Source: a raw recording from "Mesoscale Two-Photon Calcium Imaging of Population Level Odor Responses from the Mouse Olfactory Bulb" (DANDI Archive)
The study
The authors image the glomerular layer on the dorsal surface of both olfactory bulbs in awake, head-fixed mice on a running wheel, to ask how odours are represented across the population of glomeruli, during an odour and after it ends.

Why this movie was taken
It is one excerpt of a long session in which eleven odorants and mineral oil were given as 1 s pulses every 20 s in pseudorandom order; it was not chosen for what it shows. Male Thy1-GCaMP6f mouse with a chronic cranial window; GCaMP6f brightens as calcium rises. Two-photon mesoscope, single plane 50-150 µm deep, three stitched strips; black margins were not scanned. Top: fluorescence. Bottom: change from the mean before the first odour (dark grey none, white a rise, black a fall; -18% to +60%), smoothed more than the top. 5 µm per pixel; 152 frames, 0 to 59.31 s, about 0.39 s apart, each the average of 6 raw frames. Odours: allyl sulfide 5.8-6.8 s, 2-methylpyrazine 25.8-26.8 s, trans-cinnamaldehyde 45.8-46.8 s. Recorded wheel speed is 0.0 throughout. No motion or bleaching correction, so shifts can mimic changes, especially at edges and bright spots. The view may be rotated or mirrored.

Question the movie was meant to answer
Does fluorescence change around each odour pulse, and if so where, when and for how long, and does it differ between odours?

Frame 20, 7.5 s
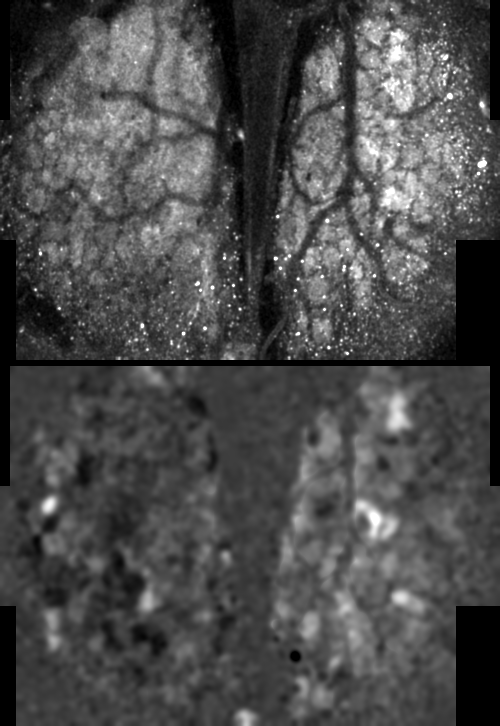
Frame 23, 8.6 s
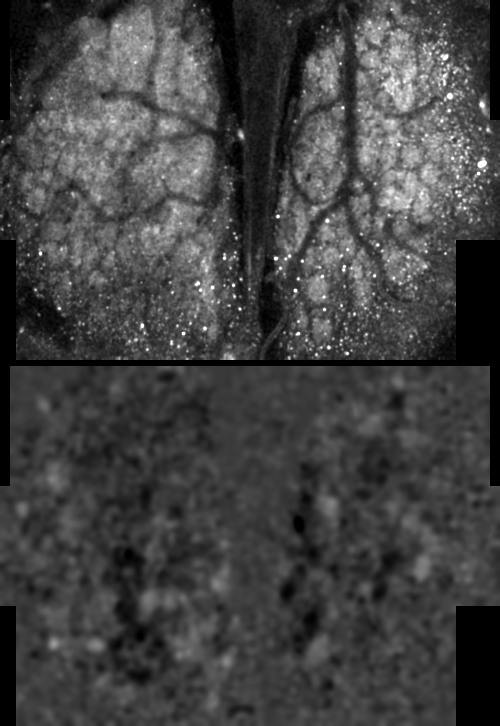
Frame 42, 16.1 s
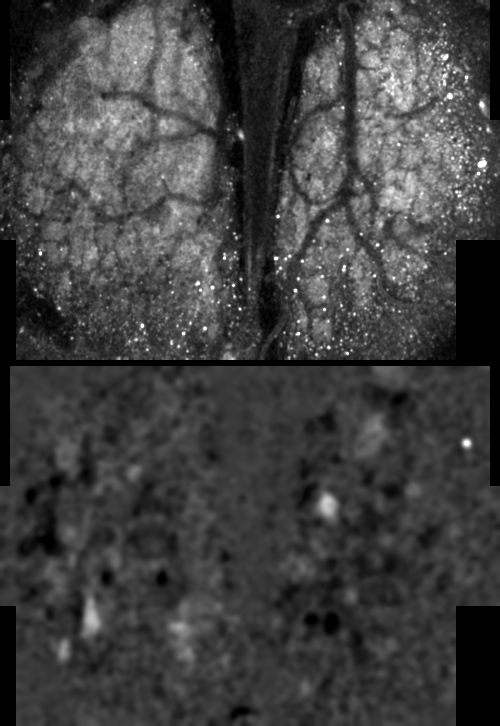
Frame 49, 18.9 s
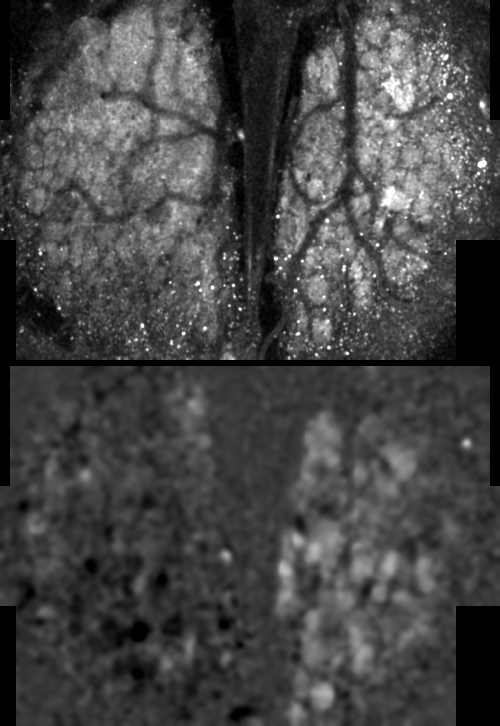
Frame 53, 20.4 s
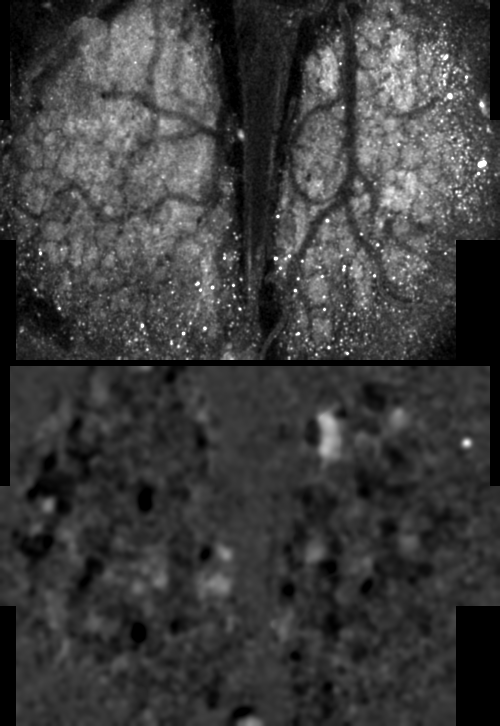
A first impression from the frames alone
One glomerulus is repeatedly out of phase with its bulb. Seen: at the same spot the glomerulus is dark or clearly weaker while neighbours rise at 9.8, 38.9, 45.6 and 53.0 s, and dark at 4.7 s. It is raised when neighbours are quiet or low at 16.1, 23.6, 28.7, 42.0, 44.0, 54.6 and 55.8 s. It also stays weak within the strong trans-cinnamaldehyde pattern at 46.3 s. This is more consistent than the three suppressions in the notes, although the notes record a peak during the 12.2 s volley. Inference: it may be inhibited by active neighbours through short-axon or periglomerular cells, or its receptor input may follow a different part of the breathing cycle.

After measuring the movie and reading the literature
One glomerulus fluctuates independently of its active neighbours
In one minute of recording from one awake mouse, a single 0.1 mm glomerulus brightened and dimmed strongly with no measurable relation to its neighbours, which rose and fell together; it was not opposed to them as first thought.

First, what could not be tested: the cause. There is no breathing trace, no cell was silenced, and the full session was not available. The claim rests on one glomerulus, one minute and one mouse, with 0 clear repeats in five other movies.

The glomerulus is real and unusual but not out of phase with its bulb. It is a round patch about 100 µm across inside a vessel loop of the right-hand bulb. Its brightness swings between about -20% and +60%, and its two halves agree at r 0.94. The tissue moved by no more than 0.1 pixel.

The listed opposite moments are there: dips of 10-20% at 9.8, 38.9, 45.6 and 53.0 s while the surround rises 14-42%, and seven rises of 25-43% with a flat surround. One claim fails: during trans-cinnamaldehyde at 46.3 s it rises 46%, like its surround (50%). It also rises with the others at 12.2 and 26.3 s.

Counting every volley changes the meaning. At 19 bulb-wide peaks it is clearly low at 6, near baseline at 8 and clearly high at 5. Its correlation with the bulb is 0.05, and between 0.01 and 0.12 in each quarter of the movie. Under one fixed rule, opposite-sign frames are no commoner than random time shifts give. The measurement can see opposition: injected inhibition half the size of the bulb signal was found in 82% of trials, and another patch gave r -0.34. Weak inhibition would be missed (36% at a quarter). Small hints remain for it: the 6 of 19 dips (p 0.13), and negative values after surround subtraction or five-frame averaging.

Such independence is uncommon here, not unique: 3 of 55 active spots in this bulb have r below 0.15, and this is the only one of the 35 most variable. An apparent second case in rec_16120016 sits at the bulb edge and rests on five frames.

Averaging six raw frames and excerpting one minute could not create a sharp round patch, but they matter. Averaging to 0.39 s aliases sniffing and may hide fast phase differences; a one-minute excerpt lets chance alignments look like a pattern; light from neighbours can mask a weak negative relation.

The likely biology, inferred, is a receptor channel with strong ongoing input. The nearest paper opened, PMC13116878, describes glomerulus-specific basal activity in awake mice driven partly by spontaneous and airflow-evoked receptor-neuron spiking; what is left as new is only this glomerulus's lack of correlation with bulb-wide volleys. The passages read in the source paper concern odour ON and OFF patterns.

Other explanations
1. Lateral inhibition by active neighbours (about 10%). For: dips at 9.8, 38.9, 45.6 and 53.0 s; 6 of 19 volleys; negative r after 0.6-0.7 surround subtraction (partly made by the subtraction itself) and after 5-frame averaging. Against: one of the two deepest dips (4.7 s, -21%) comes with quiet neighbours, though the other (45.6 s, -20%) does not; it fires with neighbours at 12.2, 26.3 and 46.3 s; larger volleys do not bring deeper dips (r +0.14); its raw slope on the bulb (0.26) is near that of a vessel (0.22; another vessel stretch gave only 0.06), so the corrected relation is near zero or slightly positive. Needed test, not runnable: silencing short-axon or periglomerular cells.
2. Input on a different part of the breathing cycle (about 10%, a special case of the best explanation). Needed test, not runnable: a breathing trace and raw 15 Hz frames. No fixed lag and no dominant rhythm at this frame rate.
3. Motion, focus or display artefact (under 3%): shifts at most 0.1 px, round profile, present in the fluorescence panel.
4. Noise (under 1%): split-half r 0.995.

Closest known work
Nearest: PMC13116878 (opened, passages). Awake mice have a stable glomerulus-specific map of basal activity; glomeruli with high basal calcium show ongoing fluctuations (their Fig. S3, not seen), driven by receptor-neuron spiking, airflow and cholinergic input. Same: a glomerulus with strong ongoing activity beside others without it. Left as new: only the measured lack of correlation with bulb-wide volleys, in one glomerulus. 
PMC3610170 (opened, passages): irregular awake mitral/tufted activity is predictable from sniff timing or global fluctuations; no decoupled glomerulus in the passages read. 
PMC7378796 (opened, passages): receptor-neuron glomeruli are mostly sniff-locked in awake mice (64.6-90.3% depending on the test), with preferred phases plotted; different cell type. 
PMC8059884, PMC4219419 (search openings only): diverse glutamate dynamics onto mitral/tufted cells; heterogeneous mitral responses. 
PMC13066794 (source, opened, passages): suppression tied to odours.

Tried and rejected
Registration in three bands (no change). Lagged correlation from -6 to +6 frames, with surrogates from -4 to +4. Conditioning on prior level: change at volleys against prior level r -0.40, against -0.63 over all frames, i.e. ordinary return to baseline. Surround subtraction. Partner glomerulus in either bulb: best r 0.28, within the shifted null of 0.20-0.34. Spectrum: no dominant peak. Matching in the same-mouse movie: unreliable. Withdrawn on checking: my first rarity figure from a 101-point grid (minimum r 0.26), because the grid missed two other low-r patches, and the one apparent repeat in rec_16120016.

